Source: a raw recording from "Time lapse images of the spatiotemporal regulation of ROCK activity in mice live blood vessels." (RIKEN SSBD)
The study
Subcutaneous arterioles of living mice were imaged by two-photon microscopy before and after focal laser ablation, used as a model of vasospasm. Mice carried a FRET biosensor for ROCK, ERK or PKA, or a calcium sensor; some received fasudil, hexamethonium, atropine or PBS.

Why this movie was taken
It is one recording of the ROCK-sensor hexamethonium group; control and fasudil recordings were also made. Hexamethonium blocks ganglionic nicotinic receptors; it was presumably given beforehand, dose unknown. Top: total sensor fluorescence (structure). Bottom: FRET/CFP ratio relative to baseline, blue 0.8 through green 1.05 to red 1.3 (higher = more ROCK activity), dim where signal is weak, grey where saturated. Channel identities are inferred. One optical plane, 145 x 36 µm, 38 frames 5.01 s apart, 0 to 183 s. Frames 1-10 are baseline; 11-13 are black; imaging resumes at frame 14 (63 s). Ablation in this pause is inferred and was not filmed; the saved target is 53% across, 61% down. The sensor is not specific to smooth muscle. Ratios are uncalibrated, unreliable in burned tissue and flowing blood, and shift with focus; motion is uncorrected.

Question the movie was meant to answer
With hexamethonium given, do the arteriole's shape and ROCK sensor ratio differ before and after focal laser ablation, and if so where and when?

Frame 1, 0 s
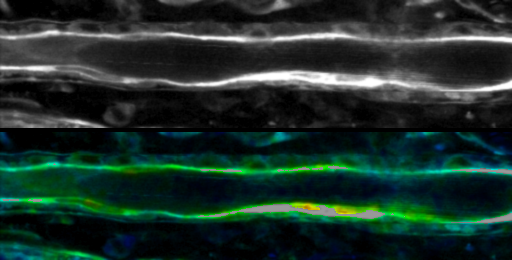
This arteriole is a muscular tube that sets local blood flow by changing its bore, and here it is relaxed enough to hold an open lumen, roughly 8 to 13 µm across and narrowest at one end and beside the thick stretch of wall. The thin, intensely fluorescent inner lining is probably endothelium. The dimmer layer outside it contains rounded profiles with dark centres, as expected of circumferential smooth muscle cells cut crosswise, with sensor-poor nuclei. The thicker stretch of the lower wall encloses darker ovals, possibly endothelial nuclei; the saved ablation target falls on this stretch.

In smooth muscle generally, calcium activates myosin light-chain kinase, while RhoA-activated ROCK inhibits myosin phosphatase, so contraction is sustained. Injury can trigger this through direct damage, released mediators or nerves. Hexamethonium blocks transmission through autonomic ganglia, but should spare local reflexes, transmitter release from damaged nerve endings and the muscle's own response. The experiment therefore asks whether constriction and ROCK activation still follow injury without ganglionic relay.

At rest, the sensor ratio is near baseline along most of the measurable wall, with no constricted segment. Small higher-ratio patches in the thick lower wall border saturated pixels, so they are weak evidence for locally raised ROCK activity.

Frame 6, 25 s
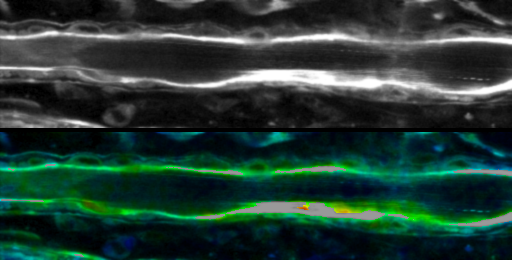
The arteriole holds a steady resting tone through these 25 s. Its lumen stays open along its whole length, and no segment narrows progressively. The thick lower wall swells inward slightly at 10 s and by about 1.5 to 2 µm at 25 s, but it slims in between, and the smooth muscle profiles outside the lining sharpen and fade as well. Pulse or breathing probably shifts the wall through the focal plane, because a real contraction would be expected to build up and narrow the bore consistently.

ROCK activity shows no sustained rise, since the ratio in the measurable wall stays near baseline. The higher-ratio patches near the ablation target shrink, move and reappear as saturation spreads around them, which further weakens the case for locally raised ROCK activity.

Faint dashed streaks run along the lumen and change position between frames. They are probably sensor-bearing blood cells or platelets caught in passing, which suggests that blood is flowing. This flicker sets the noise level that any response after ablation must exceed.

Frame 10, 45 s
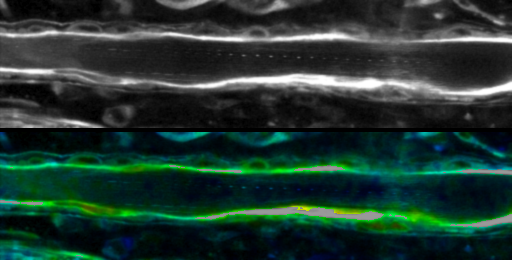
The arteriole reaches the end of baseline still relaxed, open and apparently perfused. The inward bulge of the thick lower wall at 25 s is gone by 30 s and does not return in full, while the rest of the bore barely changes. Such a quick reversal confined to one stretch fits wall movement through the focal plane better than smooth muscle contraction.

Blood is probably moving fast: at 45 s an evenly spaced row of faint spots runs along mid-lumen, most simply one passing cell or platelet caught on successive scan lines. Its speed and direction cannot be read without the scan timing.

ROCK activity stays near baseline in most measurable wall. A modestly higher-ratio patch lies inside dark ovals in the outer wall, about 30 µm from the target toward the far end. It is already visible by 20 s, fades at 25-30 s and is clear again at 45 s, about 10% above baseline. It is dim, varies between frames and may be a sensor-poor nucleus, so a focus shift could explain it, but it precedes the inferred ablation and its presence should not later be credited to injury.

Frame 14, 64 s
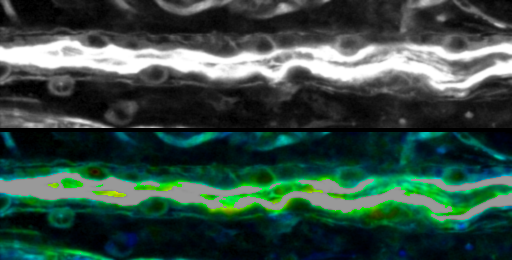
The arteriole has constricted hard along the whole imaged length. Between 45 and 64 s its 8 to 13 µm lumen closes to a slit or disappears in this plane, leaving a small gap toward the far end. The smooth muscle is the likely driver: its cell profiles now look rounder and thicker and press inward, while the endothelium, with less circumference to cover, crumples into wavy folds. Neighbouring cells move only about a micrometre, so a focus shift alone cannot explain this. The lumen streaks are gone, so flow has probably slowed or stopped.

The injury is already visible. At the target the lining is kinked and pokes outward between two muscle cells, and a hazy wedge of material, absent at 45 s, spreads a few micrometres into the tissue outside the wall. Leaked plasma or cell contents could form it, although heat-altered tissue is possible. The pause hides the onset and any spread. If the ganglionic block was effective, constriction does not need ganglionic relay, which favours direct or local triggering.

ROCK activity shows no matching rise in the measurable muscle layer, where the ratio stays near or slightly below baseline, as before injury. Rapid calcium entry probably starts the contraction. One exception is the dark centre of a rounded muscle cell at the near end, modestly raised but dim. The crowded lining is saturated, so its ROCK activity is unreadable.

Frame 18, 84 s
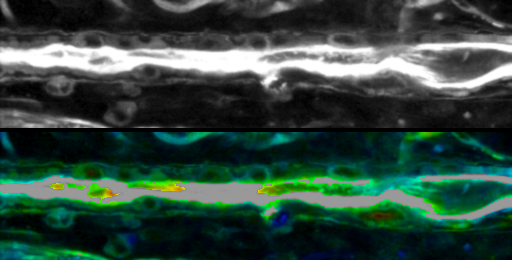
The arteriole's far end is relaxing while the rest stays largely in spasm. There the gap widens steadily from roughly 3-4 to 7-9 µm and, by 84 s, reaches the edge of the view. The smooth muscle profiles flatten and the crumpled lining straightens, as expected when muscle tension falls and blood pressure stretches the wall. Isolated specks in this pocket suggest that blood cells have entered, but not that through-flow has resumed. A thin, grainy cleft also opens beside the target, while the stretch on the near side stays shut.

At the target, bright grains appear in the hazy wedge from 69 s and by 84 s ring a dark pocket a few micrometres wide just outside the lining. The pocket could be a laser-made cavity or a swollen dying cell, and the grains burned tissue, aggregated platelets or leaked contents. Its mixed low and saturated ratios cannot be read as ROCK activity.

The readable muscle ratio now drifts up, by about 2-4% of its resting value near the closed stretch between 74 and 84 s and by less elsewhere. Two dim cell centres, one in the near-end muscle and one in the outer wall toward the far end, also rise, the latter to about 20% above baseline at 84 s. A delayed ROCK rise during sustained spasm could do this: in rat tail artery the RhoA/ROCK pathway accompanies the sustained rather than the first phase of depolarization-induced contraction (PMC11959149). However, the rise is within what focus changes can produce, so the evidence is weak.

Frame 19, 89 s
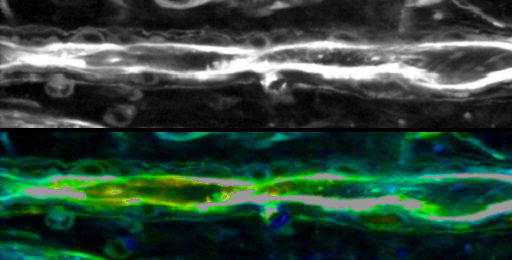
Relaxation has now reached the near side of the arteriole, leaving the tightest pinch beside the lesion. Within one 5 s interval the closed near-side stretch opens to roughly 5 µm, and its two linings separate and straighten. A nucleus-bearing cell in the lower wall also moves outward, which supports real widening as muscle tension falls and pressure refills the tube. Some nearby cells change profile slightly, so a small focus shift may exaggerate the suddenness. The extreme near end stays crowded.

Jagged material projects into the reopened lumen just short of the pinch. It could be folded, injured endothelium or adhering platelets. Oblique streaks in the far pocket probably mark moving blood cells, but flow through the pinch is not shown.

The hazy near-side lumen and its lining give raised ratios, but newly unsaturated lining, out-of-focus signal and blood make this weak evidence for ROCK activation. The small lift in readable muscle starts to fall back as the near side opens, and the far outer-wall patch weakens from its 84 s peak.

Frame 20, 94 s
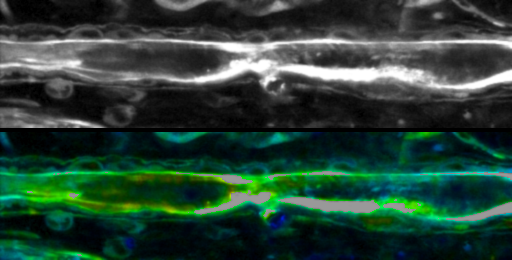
The arteriole keeps relaxing, and a diffuse spasm is becoming a focal pinch at the lesion. On the near side the lumen widens from roughly 5 to 8-9 µm, about three-quarters of its resting bore, while the nucleus-bearing cell in the lower wall moves outward and flattens. The lining also stretches thin and smooth, as expected when muscle tension falls and pressure distends the wall. The crowded near end now opens partly, and the cleft on the far side of the lesion widens too. Surrounding cells largely hold position, which argues against a focus shift alone.

At the pinch the two linings begin to separate, but granular material still bridges them. This could be injured endothelium, platelets or a tightly contracted muscle ring, so through-flow remains unproven. The jagged projections seen at 89 s have largely merged or withdrawn.

As the lining thins, more of it becomes measurable: the upper side reads near or modestly above baseline, with higher patches on the lower side. Readable muscle on the near side drops back to within about 1% of its resting ratio, so its small lift lasted only about as long as the closure there.

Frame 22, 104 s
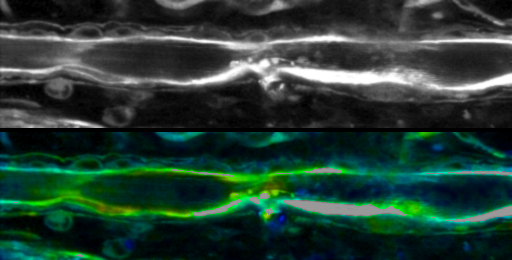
The arteriole's near side has largely recovered its bore, and blood is probably moving there again. The crowded near end opens to roughly 8 µm by 104 s as its upper wall shifts outward and its doubled lining draws apart into smoother sheets, as expected when pressure distends relaxing muscle. An inward fold remains above the nucleus-bearing cell. Most of this occurs by 99 s, when fine dashed streaks appear in the near lumen and oblique ones beyond the lesion. Moving cells on both sides make through-flow plausible, though neither their direction nor a crossing is visible.

At the pinch, a hazy gap of a few micrometres separates the upper lining from the lower. The bridging material resolves into rounded grains on the injured lower wall, possibly adhering platelets or blebbing endothelium.

ROCK activity in measurable muscle now reads at its resting level or slightly below, except for a roughly 2% excess at the far end that matches drift in tissue outside the vessel. Ratios in the near-end lumen fall as haze clears, supporting overlapping lining signal as part of the earlier elevation. The lower lining keeps higher patches, and the far outer-wall patch returns toward baseline.

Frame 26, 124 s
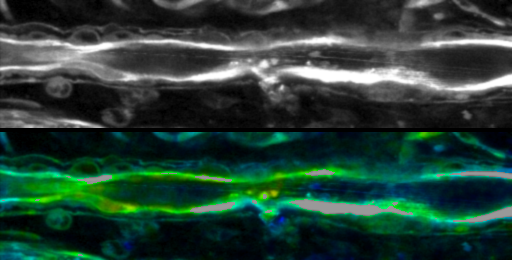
The near side of the arteriole is tightening again while the pinch at the lesion stays open. Between 104 and 124 s the bore shrinks by about 2-3 µm all along the near side, where the linings are thin and clearly separated, and by about 1 µm just beyond the lesion; the far pocket barely changes. At the near-end waist the linings draw from about 9 to 6 µm apart as the upper one dips beneath a rounded smooth muscle profile. Both linings move inward while surrounding tissue and the round cell outside the vessel hold steady, and a dark space opens between lining and outer sheath, so renewed muscle contraction is likelier than a focus shift. Falling pressure inside the vessel could also contribute.

Blood is probably crossing the lesion: from 114 s, dashed streaks approach the pinch, and by 124 s they appear to pass through its gap. Low-ratio rounded bodies beyond the grains appear and rearrange between frames, as platelets or blood cells catching there might. Outside the wall, hazy lobes spread from the lesion into the tissue, which could be leaking contents or blebs from dying cells.

ROCK activity shows no clear rise in muscle outlines. The waist's higher ratio returns with haze and saturated, overlapping lining, so it cannot be tied to the tightening.

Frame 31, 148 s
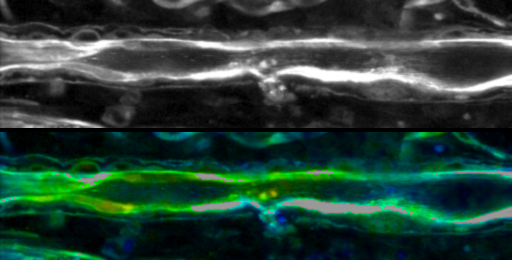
The arteriole's near side stays partly tightened, with its narrowest bore between about 134 and 148 s. The smooth stretch short of the lesion narrows a little more, from about 8 to 7 µm, and the stretch beyond the lesion to about 6 µm, while the far pocket widens slightly. The near-end waist does not close further: its linings stay about 5.5 to 6.5 µm apart, and the point into which its lumen seems to taper is a slanting sheet of lining crossing the view. Sustained partial muscle contraction could do this. The round cell outside the vessel fades from about 134 s and other nearby tissue changes from 143 s, so a shift of plane may now exaggerate it. That cell was equally faint before injury, however, when the bore was widest, so its fading alone does not show an off-centre cut.

Blood cells probably still move, since short streaks recur on both sides of the lesion. The rounded bodies beyond the grains regroup at 134 s and are gone by 138 s, suggesting transient catching rather than a growing plug. Outside the wall, the lesion's dark pocket fills with granular material, and a hazy lobe reaches furthest into the tissue at 129-143 s before fading.

The muscle cell above the waist shows a higher ratio in its dim centre, about 15-20% above baseline from 134 to 143 s, weakening by 148 s. Its rim stays near baseline, so this sensor-poor, probably nuclear region is weak evidence for ROCK activation.

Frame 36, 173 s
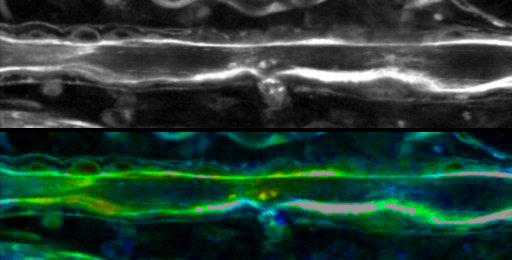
The near side of the arteriole is reopening partly rather than going back into spasm. Between 153 and 173 s its bore grows from about 7 to 8 µm along the smooth stretch, and the near-end linings draw apart to about 7.5 µm as the upper one loses its inward dip beneath the rounded muscle cell and runs almost straight. Most of this shows between 168 and 173 s, after a brief dip at 168 s that looks like wall movement. Easing muscle tension or rising pressure could widen it. The hazy sheet across the waist persists, and tissue outside the vessel still changes profile, so refocusing may contribute.

At the lesion, the upper lining straightens outward by about 1 µm, mostly after 168 s, as it might if muscle tension fell or pressure rose. Grains still cling to the injured wall without growing into a plug, and long dashed streaks suggest continuing flow. Outside the wall the lesion is now a compact granular mass with a hazy tail.

The muscle cell above the waist keeps its higher-ratio centre through 173 s, so this is more than brief flicker. However, its dim interior and near-baseline rim still make ROCK activation uncertain, and its ratio does not fall as this end reopens.

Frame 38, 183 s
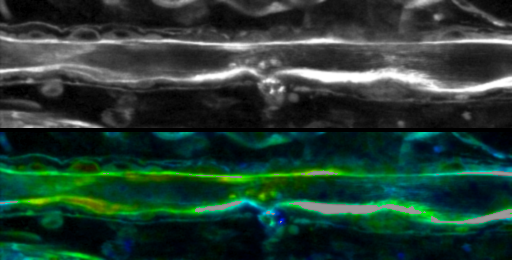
The arteriole ends the recording partly recovered: the near-side bore is about 8 µm, roughly 70% of rest, the far pocket about 11.5 µm, roughly 85%, and the lesion about 5 µm, little more than half. At 178 s the near side narrows by 1-3 µm and its lower fold thickens with haze, but by 183 s the upper lining is straight again. So brief a reversal, like the dip at 168 s, fits wall movement through focus better than renewed spasm.

The lesion remains local: grains still cling to the injured wall without plugging the lumen, and a small rounded body becomes visible in the outer wall beside it, either newly exposed or in better focus. Near-side streaks fade, so flow cannot be confirmed in this last frame.

The waist muscle cell keeps its higher-ratio centre and near-baseline rim without constricting. Overall, if the block was effective, constriction was strong and substantially reversible without ganglionic relay. Readable muscle showed no ROCK rise at 64 s and only a small, delayed one around 74-84 s that faded as the near side reopened. Saturated lining and the unfilmed onset could hide more, and whether hexamethonium weakened the response cannot be told from one vessel.

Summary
An arteriole sets local blood flow by adjusting smooth muscle tension against blood pressure. From 0 to 45 s this vessel stayed relaxed, with an 8-13 µm lumen and probable flow. By 64 s, after the unfilmed pause, it had constricted along its whole imaged length: muscle profiles rounded and pressed inward, the lining crumpled, and hazy material already lay outside the wall at the target. Calcium entry probably started this, but the onset was not filmed.

Relaxation was uneven. The far end reopened from 69 to 84 s and the near side abruptly at 89-94 s, leaving a pinch at the lesion that opened into a narrow gap by 104 s. Blood cells probably crossed it by 124 s, while grains clung to the injured wall without forming a plug. The near side then narrowed again by about 2-3 µm, was tightest at about 134-148 s, and partly reopened by 173 s; focus changes may contribute late on. At 183 s the bore was about 70% of rest on the near side, 85% in the far pocket and little over half at the lesion.

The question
Partly answered. Shape clearly differs: the 0 and 64 s frames show near-complete closure along the arteriole, 94 s shows the focal pinch, and 183 s shows incomplete recovery. Constriction therefore occurred despite the hexamethonium, if the block was effective.

For ROCK, readable muscle is unchanged at 64 s, then rises by about 2-4% of its resting ratio near the closed stretch at 74-84 s and returns to rest by about 104 s. Two dim cell centres, in the near-end muscle and the far outer wall, rise and fall over the same period; the near-end one rises again from about 129 s and stays high. A delayed, modest ROCK response fits this, since RhoA/ROCK accompanies the sustained phase of depolarization-induced contraction in rat tail artery (PMC11959149), but focus could produce changes of this size. Saturated lining and the pause could hide more.

Two control vessels also constricted strongly, and their muscle layer rose about 5-6% by the same rough measure, against about 1% in another hexamethonium vessel. A fasudil recording rose about 14%, so the measure is not specific to ROCK, and these few vessels cannot show what hexamethonium changed.

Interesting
Reopening was staggered and, on the near side, abrupt; partial tightening followed while tissue outside the vessel held steady until about 138 s. Muscle may relax at different rates along the vessel, or blood pressure may suddenly reopen a collapsed segment. The order is clear in this plane; the cause is uncertain. Fast volumetric imaging with calcium sensing and flow measurement could separate these.

Grains persisted on the inner side of the lesion through 183 s without blocking the lumen, while neighbouring rounded bodies came and went. Outside the wall, a dark pocket ringed by grains appeared by 84 s and later filled, and hazy lobes spread into the tissue until about 143 s. Limited platelet adhesion, endothelial blebbing and leakage could explain these. I am confident about persistence, but not identity. Platelet, endothelial and plasma labels, with platelet depletion, would test it.

The near-end lower fold has a small higher-ratio patch at 0 s and a broader one at 124 and 183 s, when its lining is largely unsaturated. Endothelial ROCK activity could be rising there, possibly with changing flow, but overlapping lining could mimic it. My confidence is low. Z-stacks, endothelium-restricted sensor expression, a phosphorylation-dead sensor and fasudil would help.

